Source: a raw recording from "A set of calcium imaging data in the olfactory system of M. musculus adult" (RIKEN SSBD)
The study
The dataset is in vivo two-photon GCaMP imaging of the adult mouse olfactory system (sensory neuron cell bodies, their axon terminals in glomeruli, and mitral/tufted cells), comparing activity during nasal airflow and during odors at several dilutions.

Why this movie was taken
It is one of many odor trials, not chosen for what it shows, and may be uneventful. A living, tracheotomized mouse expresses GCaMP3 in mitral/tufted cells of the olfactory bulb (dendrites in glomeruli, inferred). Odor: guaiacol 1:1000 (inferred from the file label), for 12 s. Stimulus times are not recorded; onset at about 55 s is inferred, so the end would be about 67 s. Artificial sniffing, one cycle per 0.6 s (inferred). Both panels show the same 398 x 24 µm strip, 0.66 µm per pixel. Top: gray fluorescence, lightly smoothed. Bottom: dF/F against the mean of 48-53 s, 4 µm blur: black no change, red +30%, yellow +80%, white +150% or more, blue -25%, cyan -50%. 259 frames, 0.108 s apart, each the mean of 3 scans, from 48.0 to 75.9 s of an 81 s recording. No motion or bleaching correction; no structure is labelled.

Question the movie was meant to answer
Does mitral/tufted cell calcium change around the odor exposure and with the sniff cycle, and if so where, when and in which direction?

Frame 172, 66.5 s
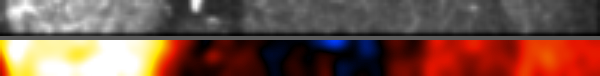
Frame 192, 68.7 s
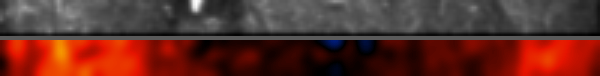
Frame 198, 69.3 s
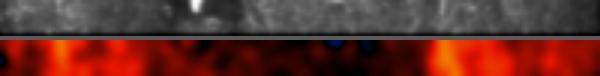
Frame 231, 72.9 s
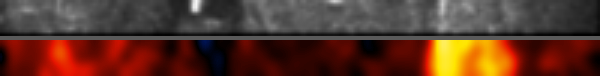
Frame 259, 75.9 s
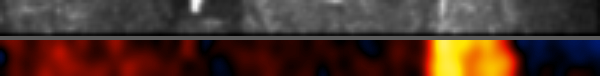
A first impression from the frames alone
A glomerulus that had faded almost completely during odor restarts after odor offset as a growing train of sniff-paced bursts. Frames: the tufts fade from about 150% at 55.7 s to about 20% by 66 s. From 68.8 s they fire again once per sniff, building to peaks of 106-116% from 70.7 s, and are still active at 75.9 s. Before odor, airflow moved them by only 1-2%, so airflow sensitivity is greatly changed or residual odor drives them. The notes report the same restart time in three other guaiacol trials, which makes a chance burst unlikely. Established: receptor neurons can adapt or enter depolarization block, and bulb inhibition can leave rebound. Guess: this receptor type is overdriven by guaiacol 1:1000 and recovers once thinning odor falls into its working range. Rebound from lateral or periglomerular inhibition, or a gain in airflow sensitivity, is also possible. A large off-response delayed by about 1.5 s and paced by inhalation is more unusual than simple adaptation.

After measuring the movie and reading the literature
Faded smell unit restarts after odor ends
In four of four repeat trials from one field, an odor-processing unit in the mouse brain nearly fell silent during a strong 12-second odor, then began firing with every artificial sniff again about 1.2 seconds after the odor effectively ended, as expected if its nasal neurons had been overdriven, though that cause was not tested.

First, what could not be tested: no odor trace, blank air, lower dilution, different odor duration, receptor-terminal recording or drug trial was available. The event is seen; its cause is inferred. The count is 4 of 4 trials of one glomerulus in one field, probably one animal.

Two glomeruli answer guaiacol strongly. The large left one follows every artificial sniff until the odor stops. The smaller one peaks first, then fades: in movie 19 from about 2.6 above baseline at 56.3 s, to half at 59.1 s, to 0.30 by 64-66.5 s. The left glomerulus drops below its odor-period troughs at 67.40-67.51 s; 1.19-1.29 s later, on frame 193 in 4 of 4 trials, the small one restarts. Sniff peaks rise over four or five sniffs to a plateau of about 1.6-1.9 and continue to the end of the clip. The outline matches the ON response. Motion, saturation, duplicate frames and averaging do not explain it. Excerpting hides only how it ends.

Two features point to overdriven receptor neurons. Sniff modulation is small at the initial plateau, grows as the mean falls, then nearly vanishes. And restart bursts carry this glomerulus's odor phase, -59 to -72 deg after against -71 to -76 deg during the fade, in 4 of 4 trials.

Several checks weakened my first reading. The small glomerulus's pre-odor airflow phase is mostly spill from neighbours: regression cuts it to 0.014-0.022 and moves its phase. The left glomerulus moves after offset to an airflow-like phase, so it does not show that odor remains in the nose. The fade is slow, and no undershoot below baseline appears. I therefore put overdrive with recovery at about 65%, release from inhibition at about 15% and slow transduction adaptation at about 12%. Raised airflow sensitivity is less likely but not excluded.

The phenomenon is known. PMC11633753 (opened) reports near-complete adaptation of a sensitive mouse glomerulus to strong odor and a rebound whose delay depends on strength; the adaptation is present in receptor terminals, survives GABA-B/D2 block, and is modelled as depolarizing block. What is left as new is small: the restart resolved sniff by sniff, on a fixed sniff, with retained odor phase. The record contains no paper text, so the source paper may already plot these trials. I score this as a clear, reproducible new case of a known kind. The decisive next step is the dataset's lower dilutions and axon-terminal trials, plus a blank and an odor trace.

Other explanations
1. Release from lateral or periglomerular inhibition, about 15%. For: the left glomerulus is strongly active during the silence and falls 1.19-1.29 s before restart in 4 of 4. Against: both glomeruli are maximal together at 55.5-57 s, and a plateau lasting over 5 s needs a continuing excitatory drive. GABA-A inhibition is untested here.
2. Slow transduction adaptation with recovery on residual odor, about 12%. For: slow fade over seconds. Against: plain desensitisation predicts weaker, not roughly five-fold stronger, responses as odor thins, unless recovery outpaces dilution.
3. Raised sensitivity to airflow after odor, about 5%. For: the left glomerulus's post-odor phase is airflow-like in 4 of 4. Against: the small glomerulus's restart has its odor phase in 4 of 4; but its airflow phase is poorly known.
4. Second odor pulse, or valve or airflow change near 68.6 s, about 2-3%. Against: left and cut-end glomeruli keep declining from 69 s to the end in 4 of 4. The fixed frame in all trials fits the fixed protocol and cannot separate clock from odor offset.
5. Motion, focus, averaging or display artefact, below 1%.

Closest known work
PMC11633753 (Sci Adv 2024, opened) is the nearest. Same: a mouse glomerulus adapts almost completely to a strong odor and rebounds after it (1.35 dF/F, N = 9), with delay depending on strength; similar dynamics in mitral/tufted somas; adaptation also in receptor terminals and not abolished by GABA-B/D2 antagonists; modelled as depolarizing block with firing resuming after the stimulus. Differs: ethyl tiglate (hexyl acetate similar) rather than guaiacol; natural breathing; the passages read do not resolve the rebound sniff by sniff or its phase. Left as new: only sniff-resolved restart on a fixed sniff and retained odor phase, in one glomerulus.
PMC4585128 (opened in passages): habituation after 30 s odor, attributed to the periphery; no rebound in passages read; cites Lecoq et al. 2009 (not opened) for fast peripheral adaptation.
PMC8369031 (opened in passages): review; calls Lecoq 2009 an exception to tonic terminal responses.
PMC5951802 (opened in passages): responses decline until odor offset; no restart in passages read.
PMC6597857 (keyword search only): artificial inhalation; no match for offset or rebound.
PMC3578271 (abstract only, not opened): juxtaglomerular neurons code odor offset.

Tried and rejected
Rejected as causes: motion, duplicate frames and saturation, general brightness change (other glomeruli decline through the restart). Frame averaging (3 scans, 0.108 s, about 65 deg of a sniff) and spatial blur limit timing to about one frame but cannot create a seconds-long, glomerulus-bounded restart in 4 of 4 trials; both halves cross threshold within one frame. Excerpting matters only in that the end of the train is not seen: it slopes down slightly after 73 s, -0.04 to -0.10 per s, in 4 of 4. The inferred odor times come from signals, not a trigger.
Withdrawn from my first draft: the left glomerulus as evidence for residual odor, and the claim that restart follows directly from the lowest dip. The minimum is at 67.83-67.94 s, about 0.7 s earlier, with a small sniff bump between.
Searches failed to retrieve the source paper or an insect depolarization-block paper; a check was refused at the search limit.

